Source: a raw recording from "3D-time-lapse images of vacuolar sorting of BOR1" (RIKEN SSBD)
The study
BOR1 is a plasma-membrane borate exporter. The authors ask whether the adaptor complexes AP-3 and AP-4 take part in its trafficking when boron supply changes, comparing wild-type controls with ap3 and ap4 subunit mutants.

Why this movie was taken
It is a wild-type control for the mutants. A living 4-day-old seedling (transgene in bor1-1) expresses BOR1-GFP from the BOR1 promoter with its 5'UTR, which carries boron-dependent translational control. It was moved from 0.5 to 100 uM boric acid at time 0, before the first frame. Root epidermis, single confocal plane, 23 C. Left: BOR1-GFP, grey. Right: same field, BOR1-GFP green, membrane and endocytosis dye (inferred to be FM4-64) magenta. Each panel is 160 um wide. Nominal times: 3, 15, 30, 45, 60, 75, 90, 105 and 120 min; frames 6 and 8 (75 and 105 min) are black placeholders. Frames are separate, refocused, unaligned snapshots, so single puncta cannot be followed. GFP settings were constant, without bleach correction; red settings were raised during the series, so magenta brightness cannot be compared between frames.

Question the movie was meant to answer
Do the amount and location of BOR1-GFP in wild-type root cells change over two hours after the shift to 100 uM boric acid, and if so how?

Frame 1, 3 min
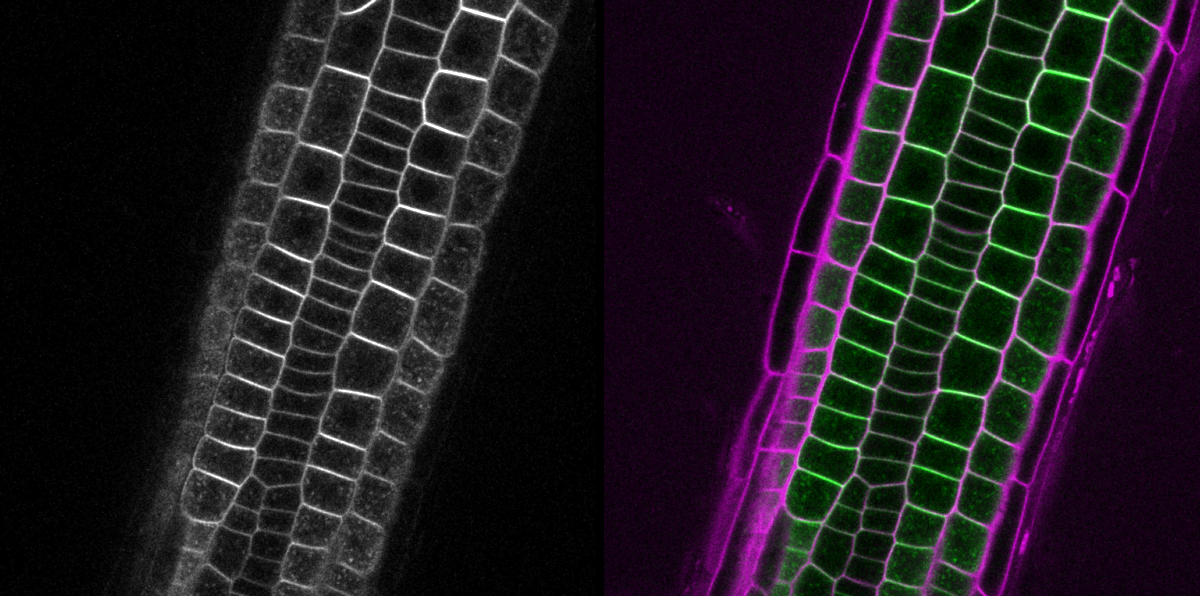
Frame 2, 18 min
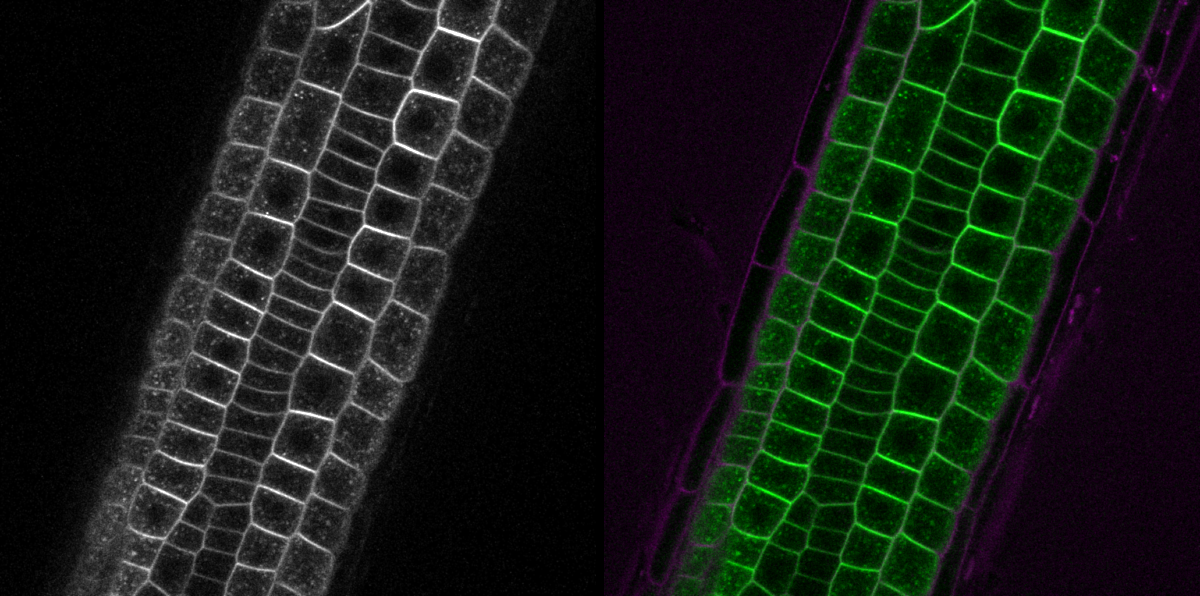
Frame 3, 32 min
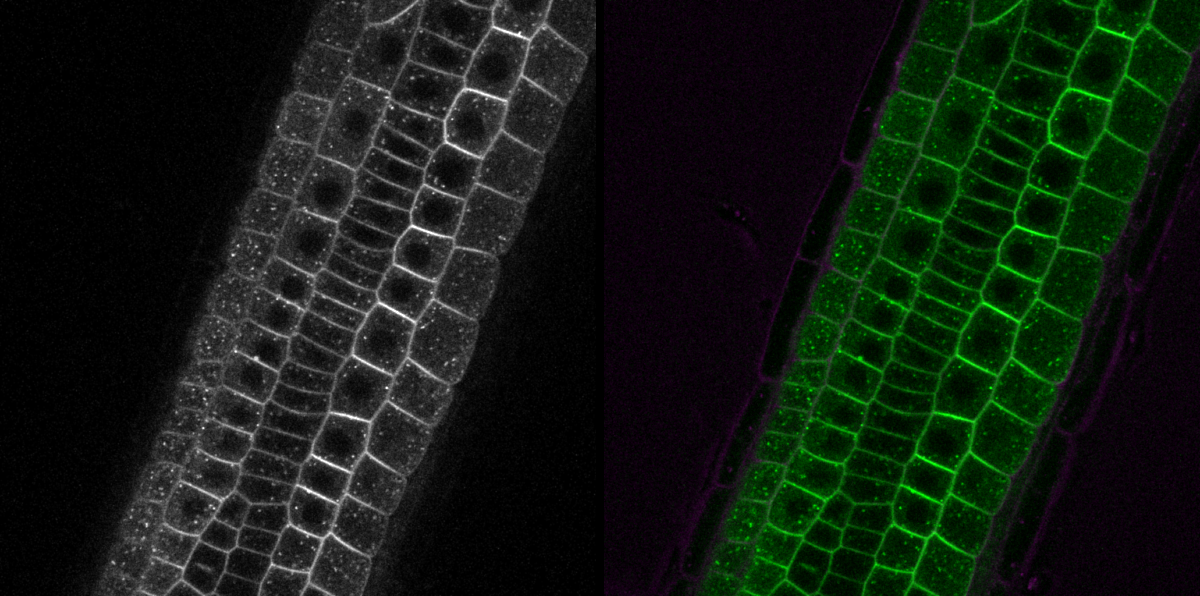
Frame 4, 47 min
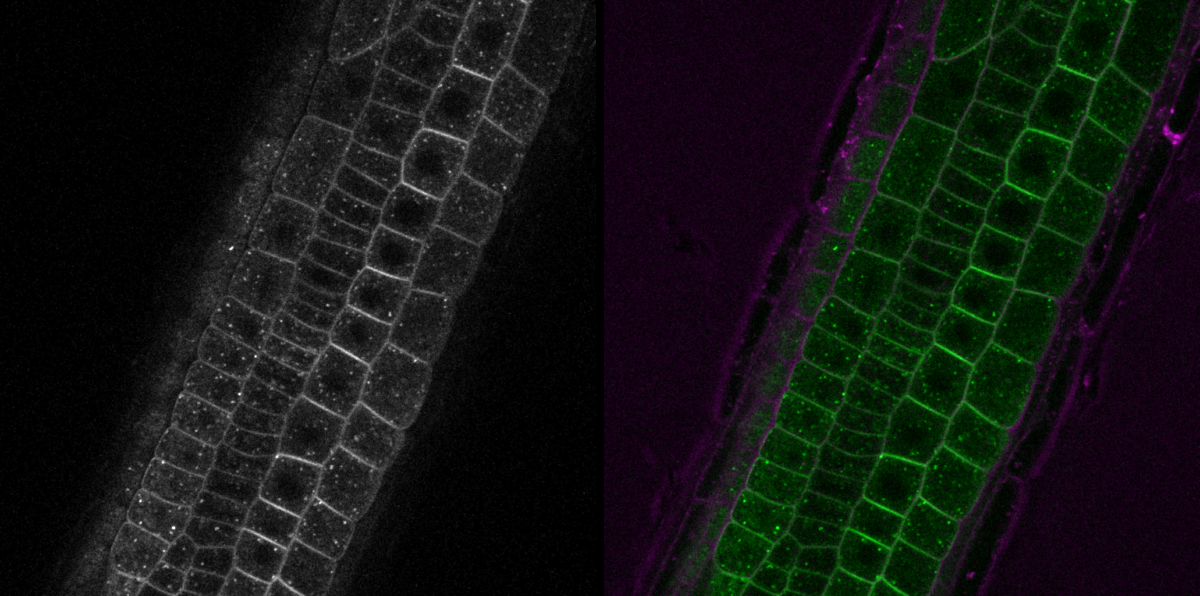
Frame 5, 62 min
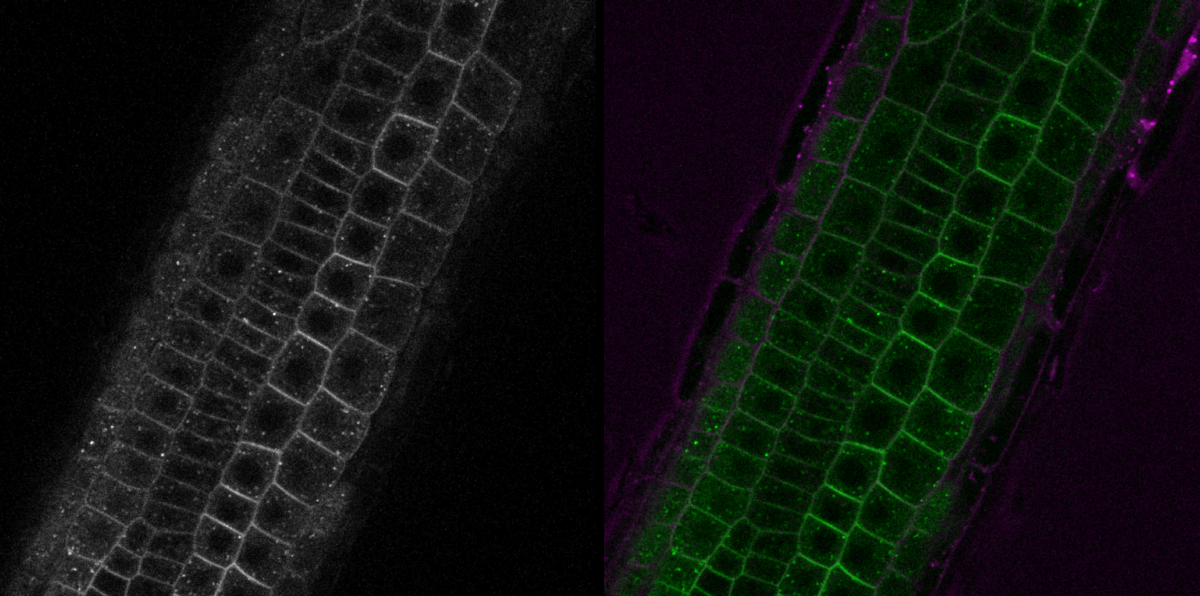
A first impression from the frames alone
Neighbouring files with similar starting BOR1 clear their end walls on different schedules. Seen: both flanking files start with strong BOR1-GFP end walls. By 32 min the walls of one file are clearly dimmer, and at 47 to 62 min the opposite file stands out as the last to keep bright walls (earlier notes: about half of its start against a fifth to a third). By 91 min the two are nearly equal. The slow file also looks poorer in bright puncta at 32 min. Inference: the files may differ in how soon endocytosis starts, in boron exposure (for example root cap cover) or in epidermal identity. A delayed start would differ from a slower rate because the files end alike. A tilted focal plane is the main alternative.

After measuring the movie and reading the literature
One root side clears BOR1 twenty minutes earlier
In one of two wild-type roots, cells on one side lost the boron transporter BOR1 from their end walls about 20 minutes before the rest after extra boron was given; the other root showed no significant side difference, and uneven arrival of boron at the mounted root is the likeliest but untested cause.

First, what is missing: no z-stack, boron-delivery control, mounting orientation or fate marker exists, so the cause is untested, and the effect is in 1 of 2 wild-type roots.

BOR1 is removed from the membrane of root cells when boron becomes plentiful. The first reader saw two files flanking a narrow file clear their end walls at different times. I matched 11 end walls in each file through all usable frames. Both start equal. At 32 min the left keeps 54% and the right 90%; at 47 min 21% and 54%; at 62 min 15% and 40%; at 91 min 9% and 13%; at 120 min 6% each. The left wall is the dimmer in 11 of 11 pairs from 32 to 62 min. Half-clearance comes at 33 and 52 min.

The scope changes. At 32 min all 5 matched outer left walls keep 50-57%, while 13 central walls keep 89% on average, and the outer right file follows the right to 62 min. This is a difference between sides of one root, not between identities of two files. Shootward walls also clear before tipward ones. Puncta are more frequent on the left at 18 min, but hardly at the stated 32 min.

Could the single-plane snapshots have produced it? Partly. BOR1 is polar, so depth can change GFP without changing dye, and the plane did move: the right file narrows, one right side wall brightens by 30% by 32 min, and the outer left file leaves the plane at 47 min. These speak against my reading. But along end walls cut from inner to outer face, GFP falls only 1.6-1.7-fold, less than the 2.6-fold gap at 47-62 min; and at 120 min the tilt remains while the gap is gone. Tilt may contribute, especially at 32 min, but is unlikely to be the whole. Display gamma was removed, no measured wall is near saturation, and both files share each scan. Dye left/right stays near 1 to 62 min but drifts to 1.34 by 120 min.

The other wild-type root has no significant difference (0.65 and 0.64 at 32 min). ap4b-2 has none; ap4m-4 has a small one. Two movies were not measurable.

Uneven boron arrival in the mount is the likeliest cause. A related study covered roots on cover glass with boron-containing gel; its use here is inferred, and a 20-min lag would need some barrier that was not seen. A pure delay fits slightly better than a slower rate, undecided.

The source paper was not found. The nearest opened paper, PMC8136889, pools cells; the side difference in one root is all that is new. Its practical value is a caution when few roots are compared.

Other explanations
1. Tilt or roll of the plane combined with stele-side BOR1 polarity: about 17% as main cause, likely a contributor.
For: the outer left file leaves the plane at 47 min; the right file's cut width already falls from 52 to 46 px by 32 min and to about 40 later; the right/outer-right side wall brightens from 20.7 to 26.9 by 32 min, as a geometry change would give. Dye cannot detect this.
Against: along end walls of the outer right file, cut from inner to outer face, GFP falls only about 1.6-1.7-fold in total and is nearly flat over the inner half, with dye flat at 3 min. The L/R gap in remaining fraction reaches 2.6-fold at 47-62 min, so depth alone would not reach it; the 1.7-fold gap at 32 min would need a shift from inner to outermost part. Tilt persists at 120 min, when the gap is gone. Nuclei appear cut in 9-10 of 10 cells in both files, but that score is near its ceiling in all frames and discriminates poorly.

2. Plant-intrinsic side difference (growth, gravity, auxin, cap cover): about 12%. Not testable here.

3. Developmental offset: about 5%. Tipward walls clear later everywhere, but the same stretch was compared.

4. Hair/non-hair identity: about 3%. L and R both flank the central file, which follows R.

5. Bleaching, saturation, display scaling: about 2%. Same scan for both; no measured wall near saturation.

The remainder is unassigned.

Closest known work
Nearest: PMC8136889 (passages read). Same: 0.5 to 100 uM boric acid, root epidermis, BOR1-GFP leaves the membrane within 120 min; cells pooled as mean±SD (67 wild-type cells, three roots). New here: only the roughly 20-min side difference in one root.

PMC4513926 (passages read): hair and non-hair files differ in PIN2 turnover. Same: file-to-file trafficking difference. Differs: cell identity, other cargo.

PMC5621839 (passages read): model of boron transporter regulation in a row of cells crossing the root. Differs: no comparison of opposite sides in the passages read.

PMC6892858 (abstract only): lateral PIN2 gradient in gravistimulated roots. Same: side asymmetry of an endocytosed transporter. Differs: stimulus, cargo.

PMC4737877 (opened, no match to search words): abstract on stele-side polarity and boron-induced BOR1 degradation.

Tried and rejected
- File identity as cause: central file follows the right flank.
- Optical loss on the left: dye L/R stays 0.84-1.02 to 62 min.
- Gradient inside the left end wall: not seen.
- Nuclear visibility as depth test: near ceiling in every frame, so weak.
- Puncta contrast at 32 min: slight; clearer at 18 min.
- Automatic outer-left value at 62 min (0.20): not relied on, file blurred.
- Delay versus rate: not separable.
- ap4m-3, ap3m-1: not measured.

